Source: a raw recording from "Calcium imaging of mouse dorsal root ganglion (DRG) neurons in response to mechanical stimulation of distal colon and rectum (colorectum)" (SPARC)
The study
The authors keep mouse DRGs connected to the distal colon and rectum ex vivo, stimulate the bowel mechanically (distension, mucosal shear) and then chemically, and image which DRG neurons respond and where they lie.

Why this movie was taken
It is one of many recordings made to survey colorectal neurons across ganglia, not one chosen for its content. It shows the L1 DRG of a male, 8.8 weeks, saline group. VGLUT2 sensory neurons express GCaMP6f (brighter when calcium rises); few of a ganglion's neurons serve the colon. The stimulus, inferred from the file name, is probably graded distension (15 to 60 mmHg); onset times are not recorded. Top: widefield fluorescence, reduced in size. Bottom: the same field, aligned, showing local rise over baseline relative to surroundings (black none, white 4%), smoothed; it hides whole-field changes, and movement, focus shifts or debris can light it up. Rings or crescents appearing when tissue shifts are probably dust. 175 frames, one kept in 20 of 3500, listed as 0 to 34.8 s, so brief events can be missed. Scale not recorded; the record's pixel size and frame rate do not fit this file.

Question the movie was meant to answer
Do any neurons in this ganglion change their calcium signal during the recording, and if so which, when and for how long?

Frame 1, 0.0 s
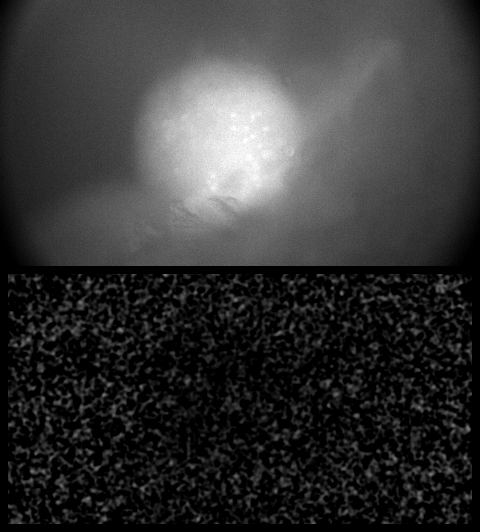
The L1 dorsal root ganglion is the rounded, bright body at the centre, packed with the cell bodies of sensory neurons. The fainter band leaving it on one side, and probably the broader one opposite, are the nerve and root carrying their axons. Each neuron's single axon splits, one branch running to the periphery and the other to the spinal cord. For the few that serve the colon, stretch of the bowel wall is known to open mechanosensitive channels in the endings. Spikes then travel toward the cord and can invade the soma, where voltage-gated channels admit calcium. GCaMP6f in VGLUT2 neurons reports that entry, lagging and outlasting the spikes, so the probable graded distension asks which somata the bowel can drive.

At present the ganglion looks quiet or nearly so. Some twenty small somata stand out, mostly in the half nearest the clearer nerve band, above a diffuse glow from deeper, out-of-focus neurons. Their steady brightness probably reflects strong expression, shallow position or raised resting calcium, and one frame cannot separate these. The local-rise map holds coarse grain across ganglion and background alike. One faint soma-sized spot in the half away from that nerve is scarcely stronger than the grain, so it cannot yet be called a response.

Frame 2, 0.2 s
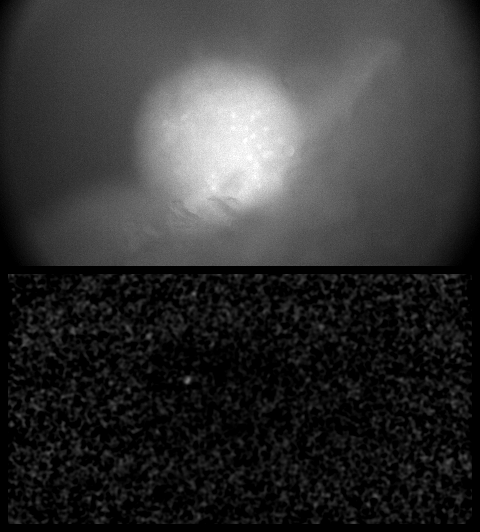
One neuron may be taking up calcium. The faint spot in the half of the ganglion away from the clearer nerve band has become a single soma-sized rise that stands clear of the grain, and the raw image shows a small soma there that now stands out slightly more. If this is real, spikes have probably reached that cell body and opened its voltage-gated calcium channels, and GCaMP6f is reporting the entry. A lone responder would fit a ganglion in which few neurons serve the colon, but spontaneous firing would look the same, and the stimulus onset is unknown. Because the cell may already have been raised in the first frame, its true onset could lie before the recording.

The evidence is still two frames long, and weaker specks also lie outside the ganglion, where no neurons are expected. The ganglion and the folds at its lower edge have not moved, however, so a tissue shift is an unlikely cause. A calcium transient should persist and then decay in the same cell. The brighter somata near the nerve show no comparable rise.

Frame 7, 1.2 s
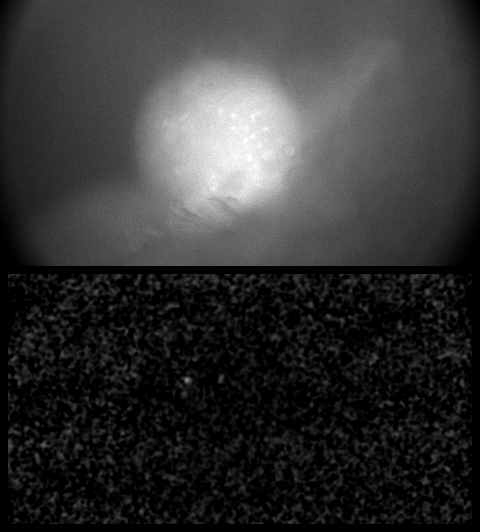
The first neuron has kept its calcium signal for about a second, which makes a real transient more likely than the single earlier glimpse did. Its local rise stays fixed on the same soma, strengthens slightly by 0.4 to 0.8 s, then is a little weaker at 1.2 s. In mouse DRG somata GCaMP6f is reported to return to baseline within one to two seconds of a spike (PMC6513768), so one short burst could explain this, as could a few continuing spikes; the sampling cannot tell them apart.

A second neuron, in the upper middle of the ganglion, may be starting to respond. Its soma stands out more in the raw image at 1.2 s, with a faint matching spot in the map that was absent at the start. The spot is only just above the flicker, so it needs to persist. The bright somata are about as sharp as in the first frames and the tissue has not moved, so neither focus nor movement readily explains either signal. Most of the ganglion's neurons show no rise, and neither candidate can yet be tied to the bowel.

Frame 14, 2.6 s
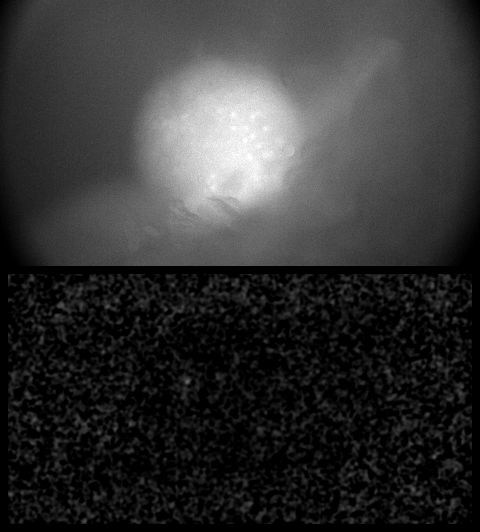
The first neuron still holds a raised calcium signal more than two seconds after it appeared, so a single brief burst now explains it less well. Its local rise stays on the same soma, falls to about half or less at 1.8 to 2.0 s, returns to its earlier height within 0.2 s at 2.2 s, and is declining again by 2.6 s. A soma that is only clearing calcium should not rebound, so renewed spikes probably topped it up while pumps and mitochondria removed the load. The dip lasts only two sampled frames, so this reading is tentative. The somata as a group have not lost sharpness, so focus does not account for the fading.

The possible second neuron, in the upper middle, is only weakly supported: its spot faded by about 1.6 to 1.8 s and came back faintly from 2.2 to 2.6 s, close to the flicker. No other soma shows a sustained rise.

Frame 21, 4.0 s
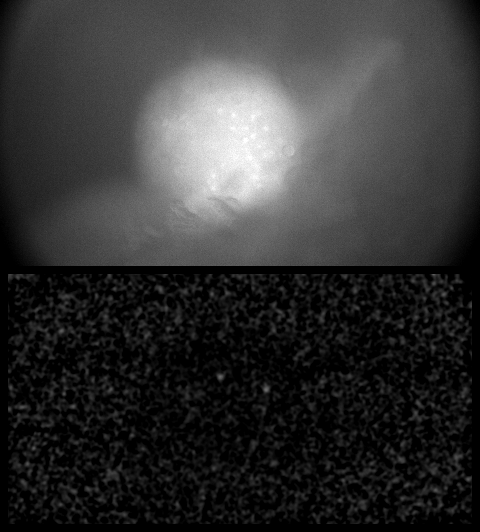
Two neurons are now taking up calcium as the first returns to baseline. The first cell's local rise is weak at 2.8 to 3.2 s and lost in the flicker by about 3.6 s, so its signal lasted a little over three seconds. If it is calcium, firing has probably stopped and pumps have cleared it.

The upper-middle soma, only hinted at earlier, climbs from about 2.8 s, is strongest near 3.6 s and is weaker by 4.0 s. A third neuron, toward the clearer nerve band, rises from about 3.0 to 3.2 s and still holds at 4.0 s. Their overlapping but unequal time courses could mean separately firing axons, perhaps with different stretch thresholds.

The ganglion has stayed still throughout and its bright somata have kept the same sharpness, so movement or focus explains these three sequential signals poorly. Spontaneous firing remains as likely as bowel stretch, because no stimulus time is known. Most other neurons remain at baseline.

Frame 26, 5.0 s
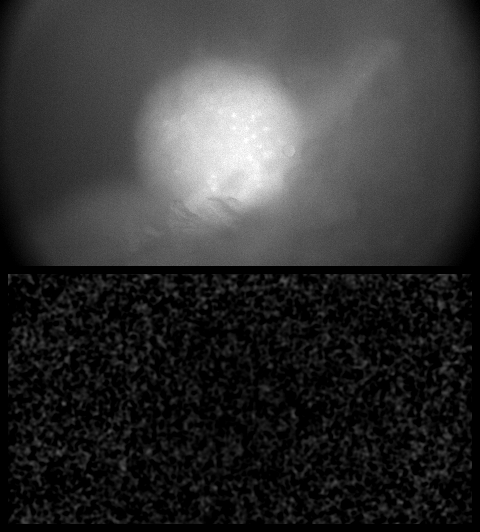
The two later neurons are clearing their calcium, so by 5.0 s almost nothing is above baseline. The upper-middle soma fades first, weak by 4.4 s and gone by about 4.6 s. The third neuron, toward the nerve, is still at its peak at 4.6 s, then falls through 4.8 s to a faint remnant at 5.0 s, an episode of about two seconds. If these are calcium signals, firing stopped at different times and pumps then cleared each cell body independently. A fall spread over at least 0.4 s is brisk but credible for a small rise reported by GCaMP6f.

The whole ganglion slips slightly, by under a tenth of a soma's width, between about 4.0 and 4.6 s. The third neuron's signal continues through that slip unchanged and falls only afterwards, so the movement did not create it. The somata as a group keep their sharpness, so the loss is probably not optical. No candidate has stayed raised as a slowly adapting afferent might under maintained stretch, though spontaneous or brief firing remains possible.

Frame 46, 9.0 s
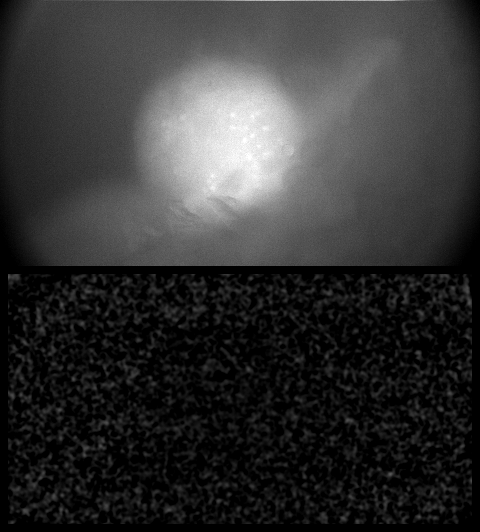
The ganglion is pulled to a new position and held there, while its neurons stay quiet. Between about 6.2 and 7.0 s the somata and folds all shift the same way, by roughly a seventh of a soma's width, more than twice the slip at 4.2 to 4.6 s and in the opposite direction, and they keep that position to 9.0 s. A pull that is applied quickly and then held is what filling the bowel could transmit along the nerve, so it is probably the start of a distension; the earlier slip may then have been the release of a smaller one. Pressure is not recorded, so this is inference.

The third neuron's remnant is gone by 5.4 s, and from then to 9.0 s no neuron holds a convincing calcium rise. A faint spot near the nerve-side edge at 5.4 to 7.0 s is strongest at 6.6 s, during the pull, and lies beside a pale ring, so movement explains it better than spikes.

If the bowel is being stretched, the silence means this level does not promptly drive these neurons. In mouse, low-threshold muscular afferents are known to be rarer in the splanchnic supply, which includes L1, than in the pelvic supply (about 10% against 21% of mechanosensitive afferents; PMC6288476).

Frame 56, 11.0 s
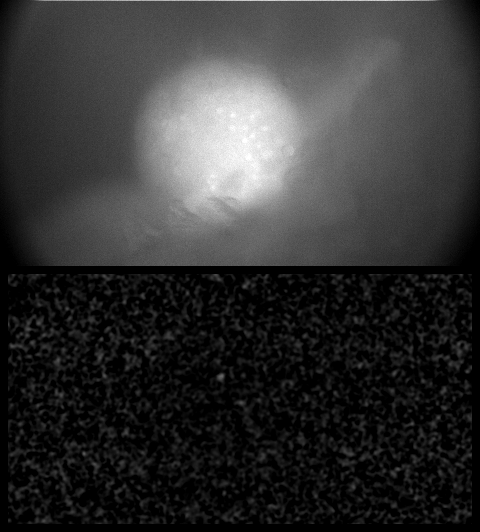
The upper-middle neuron is taking up calcium again after more than five quiet seconds. Its local rise is absent through 10.6 s, clear at 10.8 s and stronger at 11.0 s, so it took 0.4 s or less, fast enough for a spike burst to open the soma's calcium channels and load GCaMP6f. The spot sits on the same soma that was raised from about 2.8 to 4.4 s, so this is a second episode in one cell.

The ganglion has been held still in its new position since about 7.0 s, and the bright somata keep their sharpness, so neither movement nor focus readily produces this rise. If that held shift is a distension, the neuron began to fire about four seconds into it. That is far longer than conduction along the nerve should take, so either tension or bowel contraction had to build up, or the firing is spontaneous. The other neurons stay at baseline.

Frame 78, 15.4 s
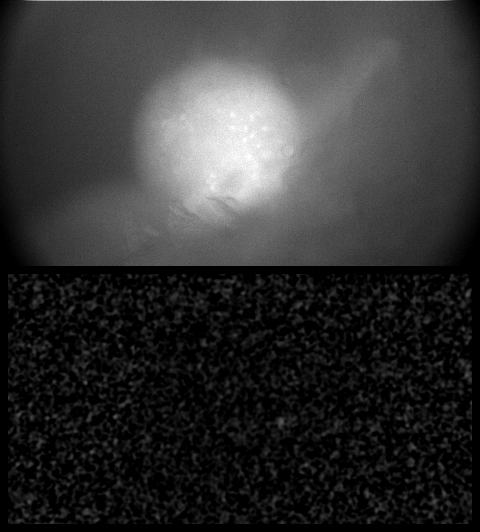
The upper-middle neuron held its calcium signal for more than four seconds, so the rise at 11.0 s was not a single-frame flicker. Its local rise stays on the same soma, peaks near 11.4 s, weakens at 11.8 to 12.0 s, is strong at 12.4 s, dips at 13.2 to 13.6 s, is strong again at 14.0 s, weak from 14.6 to 15.0 s and gone by 15.4 s. A single brief burst should decay smoothly, so repeated spikes probably reloaded the soma while pumps cleared it.

The ganglion returns to its starting position at about 12.6 s, having been held displaced for about six seconds. At about 14.8 s it is pulled the same way again, roughly 1.6 times as far. A release followed by a larger pull is what graded distension would produce. The neuron's signal passes through the release without a break, so it is not made by movement. It ends just as the new pull arrives; that could be chance, or the shift may have hidden its last part.

The faint spot at the nerve-side edge at 15.4 s lies beside the pale ring and appears as the tissue moves, so it is probably not a neuron. The other somata show no sustained rise, and a bowel origin remains unproven.

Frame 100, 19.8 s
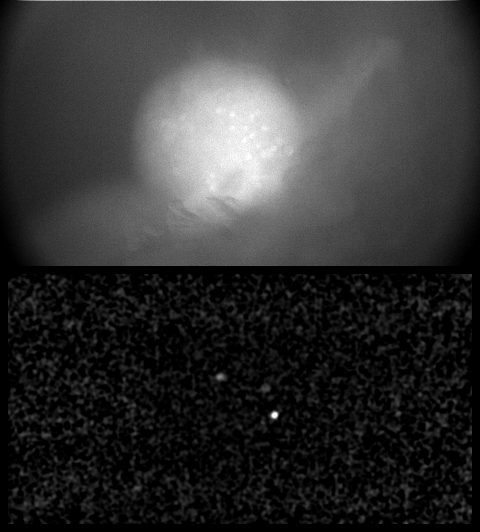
A neuron toward the nerve-side edge is now taking up calcium far more strongly than any earlier candidate. Its local rise is faint at 17.6 s, reaches the top of the 4% scale by 18.4 s and stays there through 19.8 s, while a distinct soma emerges from the glow in the raw image, near the pale ring but separate from it. A rise within about 0.8 s followed by a hold suggests repeated spikes loading the soma faster than pumps clear it; the saturated map would hide changes at its peak.

The upper-middle soma rises again more weakly, from about 18.4 s and clearly by 19.8 s. A third soma is beginning to rise at 19.8 s, and it lies where the third neuron was active from 3 to 5 s.

All this happens while the ganglion is held still in its larger displacement, so neither movement nor focus explains it. If that displacement is a stronger distension, the first of these neurons fired nearly three seconds after it began and the others later. Different stretch thresholds or slowly building tension could stagger them, but spontaneous firing remains possible.

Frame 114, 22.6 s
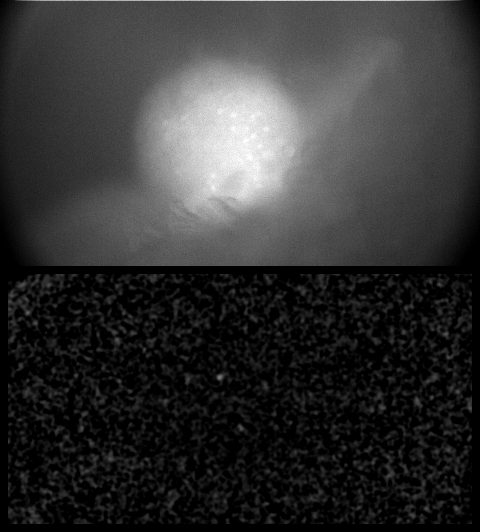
The strongly responding nerve-side neuron is now clearing its calcium, after an episode of nearly five seconds. Its local rise stays at the top of the scale through 20.4 s, falls clearly by 20.8 s, remains at that lower level until 21.6 s, then drops through 22.2 s and is gone by 22.6 s. The first fall fits firing that slows or stops while pumps extrude calcium; the intermediate level could mean a few continuing spikes or slow clearance.

The third neuron, just starting at 19.8 s, is well raised from 20.0 s and strongest at 21.2 to 21.6 s, gaining while its strong neighbour weakens. It is the same soma that was active from 3 to 5 s, so it has now responded twice.

The ganglion springs back to its starting position at about 21.2 s. Neither cell changes abruptly with that movement; both decline over the following second, as they might if release of the bowel removed their drive. The upper-middle neuron dims around 20.6 to 20.8 s, recovers, and is still raised at 22.6 s, more than a second after the release, which fits a held stretch less well. A bowel origin is plausible for the first two but unproven.

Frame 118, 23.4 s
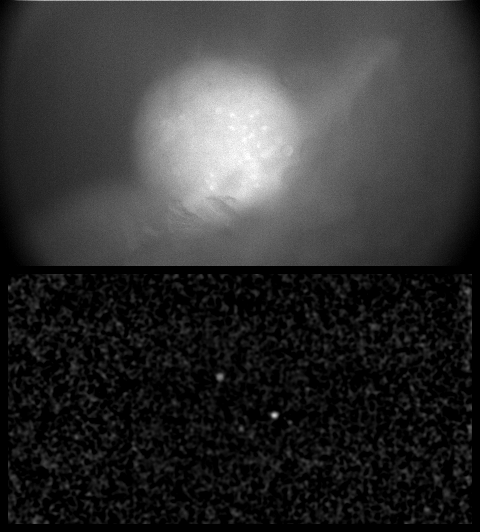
The nerve-side neuron that responded strongly from about 18 to 22 s is taking up calcium again, on the same soma. Its local rise is absent at 22.6 s, barely visible at 22.8 s, clear at 23.0 to 23.2 s and strong by 23.4 s. A rise within about 0.6 s suggests a new spike burst reloading a soma that had only just cleared.

The ganglion is pulled once more at 23.2 s, in the same direction and farther than before, about a third of a soma's width. The held shifts have grown each time, as stepped distension should produce. The neuron's signal begins faintly 0.2 to 0.4 s before the tissue visibly moves and steepens with it. Pressure might reach the endings before the nerve transmits the pull, or the firing may be spontaneous and merely coincide; one onset cannot decide.

The upper-middle neuron simply holds its calcium rise, little changed across the pull, so its signal is not made by movement. A faint spot lower in the middle stays weak, and most neurons remain at baseline.

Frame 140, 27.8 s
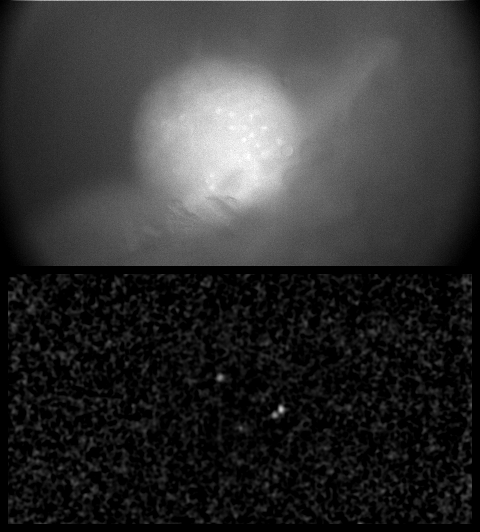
A second nerve-side neuron, immediately beside the first and nearer the ganglion's edge, takes up calcium as the first begins to clear it. The first, inner cell's local rise tops the scale from about 24.2 to 25.4 s and weakens from 25.6 s. Its neighbour, undetected until about 25.6 s, is strong at 26.4 to 27.0 s, and a distinct soma stands out there in the raw image. The inner cell then reloads: lowest near 26.6 s, it is strong again at about 27.2 s before both weaken by 27.8 s. The two spots keep separate positions, so this is not one soma displaced by movement, and the inner one is the cell that fired from 18 to 22 s.

The rebound implies fresh spikes in the inner cell rather than passive clearance. Separate firing probably explains the staggered peaks, but coupling between neighbouring somata cannot be excluded.

The upper-middle neuron's signal drops to about half at 24.2 s, peaks at 26.0 to 26.4 s and is falling again by 27.8 s, as intermittent spiking would produce. Throughout, the ganglion is held still in its largest displacement, so these changes in individual cells are not movement. Most neurons stay at baseline. If the shift is distension, it is drawing in a neuron silent during the smaller ones, though that is not proof of a bowel origin.

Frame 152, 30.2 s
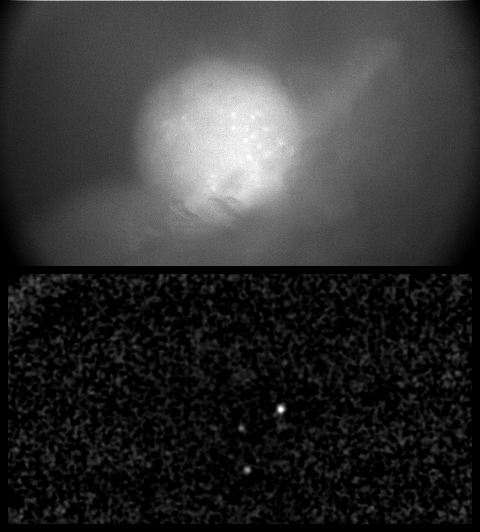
The two adjacent nerve-side neurons now separate clearly in time, as calcium persists in one and clears from the other. At 28.2 s the inner cell has reloaded once more and is the stronger, its edge-side neighbour the weaker. Both are strong at 28.6 s, then the inner cell fades through 29.0 and 29.4 s and is undetectable by 29.8 s. The edge-side cell brightens and stays strong at 30.2 s, only slightly below its peak. Renewed spikes probably reloaded it while the inner cell's firing slowed and its pumps caught up. Opposite changes in such close somata argue against an optical cause, and against tight coupling.

The ganglion springs back to its starting position between about 29.4 and 29.8 s. The inner cell was already fading before this, and the edge-side cell continues through it, so neither change is made by the movement. The upper-middle neuron's signal is gone by about 28.6 s, well before the release.

A new spot beside the lower folds strengthens with the release, faint at 29.6 to 29.8 s and clear at 30.2 s. The tissue has been in this same position before, at 21.6 to 23.0 s, without such a spot, so displacement alone does not explain it; a neuron with no distinct resting soma is possible. A weaker spot in the lower middle stays unproven.

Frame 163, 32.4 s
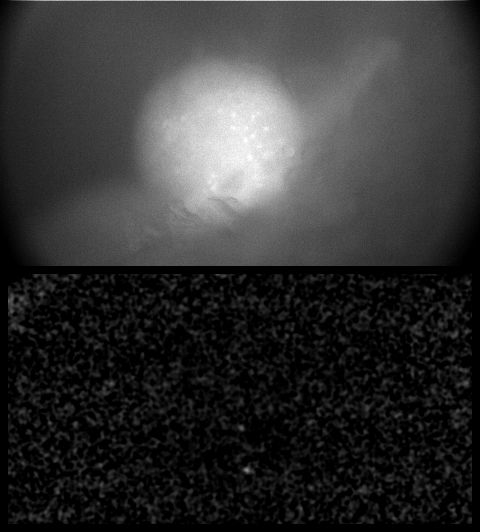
The edge-side nerve neuron is clearing its calcium, ending the strongest signal left in the ganglion. Its local rise steps down from 30.2 s through 30.6 and 31.0 s, is faint by 31.6 s and barely detectable at 32.0 s, and its soma sinks back into the glow. A progressive fall over about 1.5 s, with no visible reload, fits firing that has stopped while pumps and mitochondria remove calcium and GCaMP6f releases it. It begins about half a second after the ganglion was released, with the tissue lying still and its somata as sharp as before, so it is probably real clearance, perhaps because the bowel's drive has ended.

The upper-middle neuron shows a brief, weak rise near 31.2 to 31.8 s, gone by 32.0 to 32.2 s. Coming after the release, it looks more like spontaneous firing than a response to held stretch.

The spot beside the folds is strongest at about 30.2 to 31.0 s and slightly weaker by 32.4 s, fixed in place. Tissue that had merely moved should give a constant offset, and the ganglion has rested here before without it, so a neuron taking up calcium after the release is a reasonable reading, although no distinct resting soma marks it. The lower-middle spot stays weak and steady. Most neurons remain at baseline.

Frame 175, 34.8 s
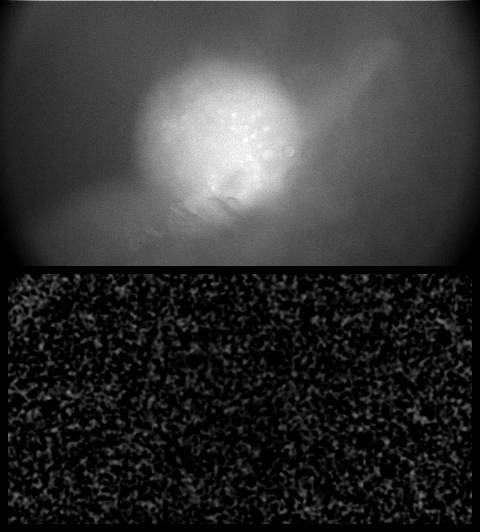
The ganglion ends the recording quiet: no neuron is convincingly above baseline at 34.8 s, and the nerve-side and upper-middle cells hold no new calcium rise. The spot beside the folds decays through 32.8 s and is lost by about 33.6 s while the tissue lies still. A rise and fall over about four seconds at one fixed place fits a neuron's calcium transient better than displaced tissue, but with no resting soma it stays a candidate. The lower-middle spot has crept up slowly and then stayed nearly level for over ten seconds without transients, which looks more like slow drift than firing. Coarser grain at 34.8 s could hide small rises.

Over the recording, the best-supported responders are the inner nerve-side neuron (about 17.6 to 22.4 s and 22.8 to 29.6 s) and its edge-side neighbour (25.6 to 32 s). The upper-middle neuron (about 2.8 to 4.4, 10.8 to 15.2 and 18.4 to 28.4 s) and the third neuron (3 to 5 and 19.8 to 22.6 s) were each active repeatedly on one soma. Most neurons never responded detectably.

The ganglion's held shifts, each larger than the last, probably mark the distension steps. The two nerve-side cells appear only around the two largest, whereas the upper-middle cell also fires between steps, so distension and spontaneous firing are both plausible causes.

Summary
Sensory neurons of the L1 ganglion send one axon branch to the periphery and one to the spinal cord. Spikes that invade the soma open voltage-gated calcium channels, and GCaMP6f reports the entry until pumps and mitochondria clear it. Here most neurons stayed at baseline while at least five showed local rises.

A far-side soma was raised from the start to about 3.4 s, perhaps from before the recording. The upper-middle neuron was active at about 2.8 to 4.4, 10.8 to 15.2 and 18.4 to 28.4 s, and a third neuron toward the nerve at 3 to 5 and 19.8 to 22.6 s. The strongest signals came from two adjacent nerve-side cells: the inner from 17.6 to 22.4 and 22.8 to 29.6 s, its edge-side neighbour from 25.6 to 32 s. A spot beside the lower folds, possibly a neuron, rose at 29.6 s and decayed by 33.6 s.

The whole ganglion also moved in steps: released at about 4.2 s, then pulled and held at 6.4 to 12.6, 14.8 to 21.1 and 23.2 to 29.6 s, each pull larger, in proportions near 1:2:4:5 counting the first release. These are probably the four distension steps, 15 to 60 mmHg, transmitted along the nerve. The bright somata kept their sharpness, so focus drift explains little.

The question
Yes. Best supported are the inner nerve-side cell (clear at 18.4 to 21.6, 23.4 to 25.6, 27.2 and 28.6 s) and the edge-side cell (26.4 to 27.4 and 28.6 to 30.8 s). The upper-middle and third neurons are well supported too, because each returned on the same soma. The far-side cell is supported because the same soma rose strongly in a companion shear recording of this field, where the third neuron also rose. No convincing rise appears at 9.0 or 34.8 s. Whether the bowel drove them is not settled: pressure is not recorded, the tissue steps are indirect, and onsets lag them by two to four seconds or, once, slightly precede them. The listed clock is uncertain: the holds last about 6.3 s, whereas this preparation's published steps last 5 s (PMC6513768).

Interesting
1. The inner nerve-side cell fired only around the two largest tissue steps and the edge-side cell only during and just after the largest. That would fit afferents with high stretch thresholds, but one series cannot exclude chance, and their late onsets are unexplained. My confidence is low to moderate. Repeating the steps in shuffled order with recorded pressure would test it.

2. These two adjacent cells peaked at different times (24 to 31 s), partly in opposite directions, while the inner one reloaded at about 27.2 and 28.5 s. They are probably separate afferents. Weak interaction through satellite glia is possible, since some DRG neurons are dye-coupled to the glia around neighbouring neurons (PMC9916822). I am sure of the timing but not the cause. Full-rate recording with and without a gap-junction blocker would test this.

3. The upper-middle neuron was active three times, with irregular waxing and waning that ran on through two tissue releases, and rose weakly once more near 31.5 s. It could be spontaneously active or driven by bowel contractions. Recording with the bowel undistended, then blocking conduction in the peripheral nerve, would separate these.

4. Many of the persistently bright somata never rose detectably, whereas the strongest responders emerged from the glow. Resting brightness may reflect expression, depth or raised calcium rather than excitability. I am fairly sure of the pattern, but not of its meaning. Stimulating the nerve electrically, with a calcium-insensitive reference label, would show whether bright cells can respond.

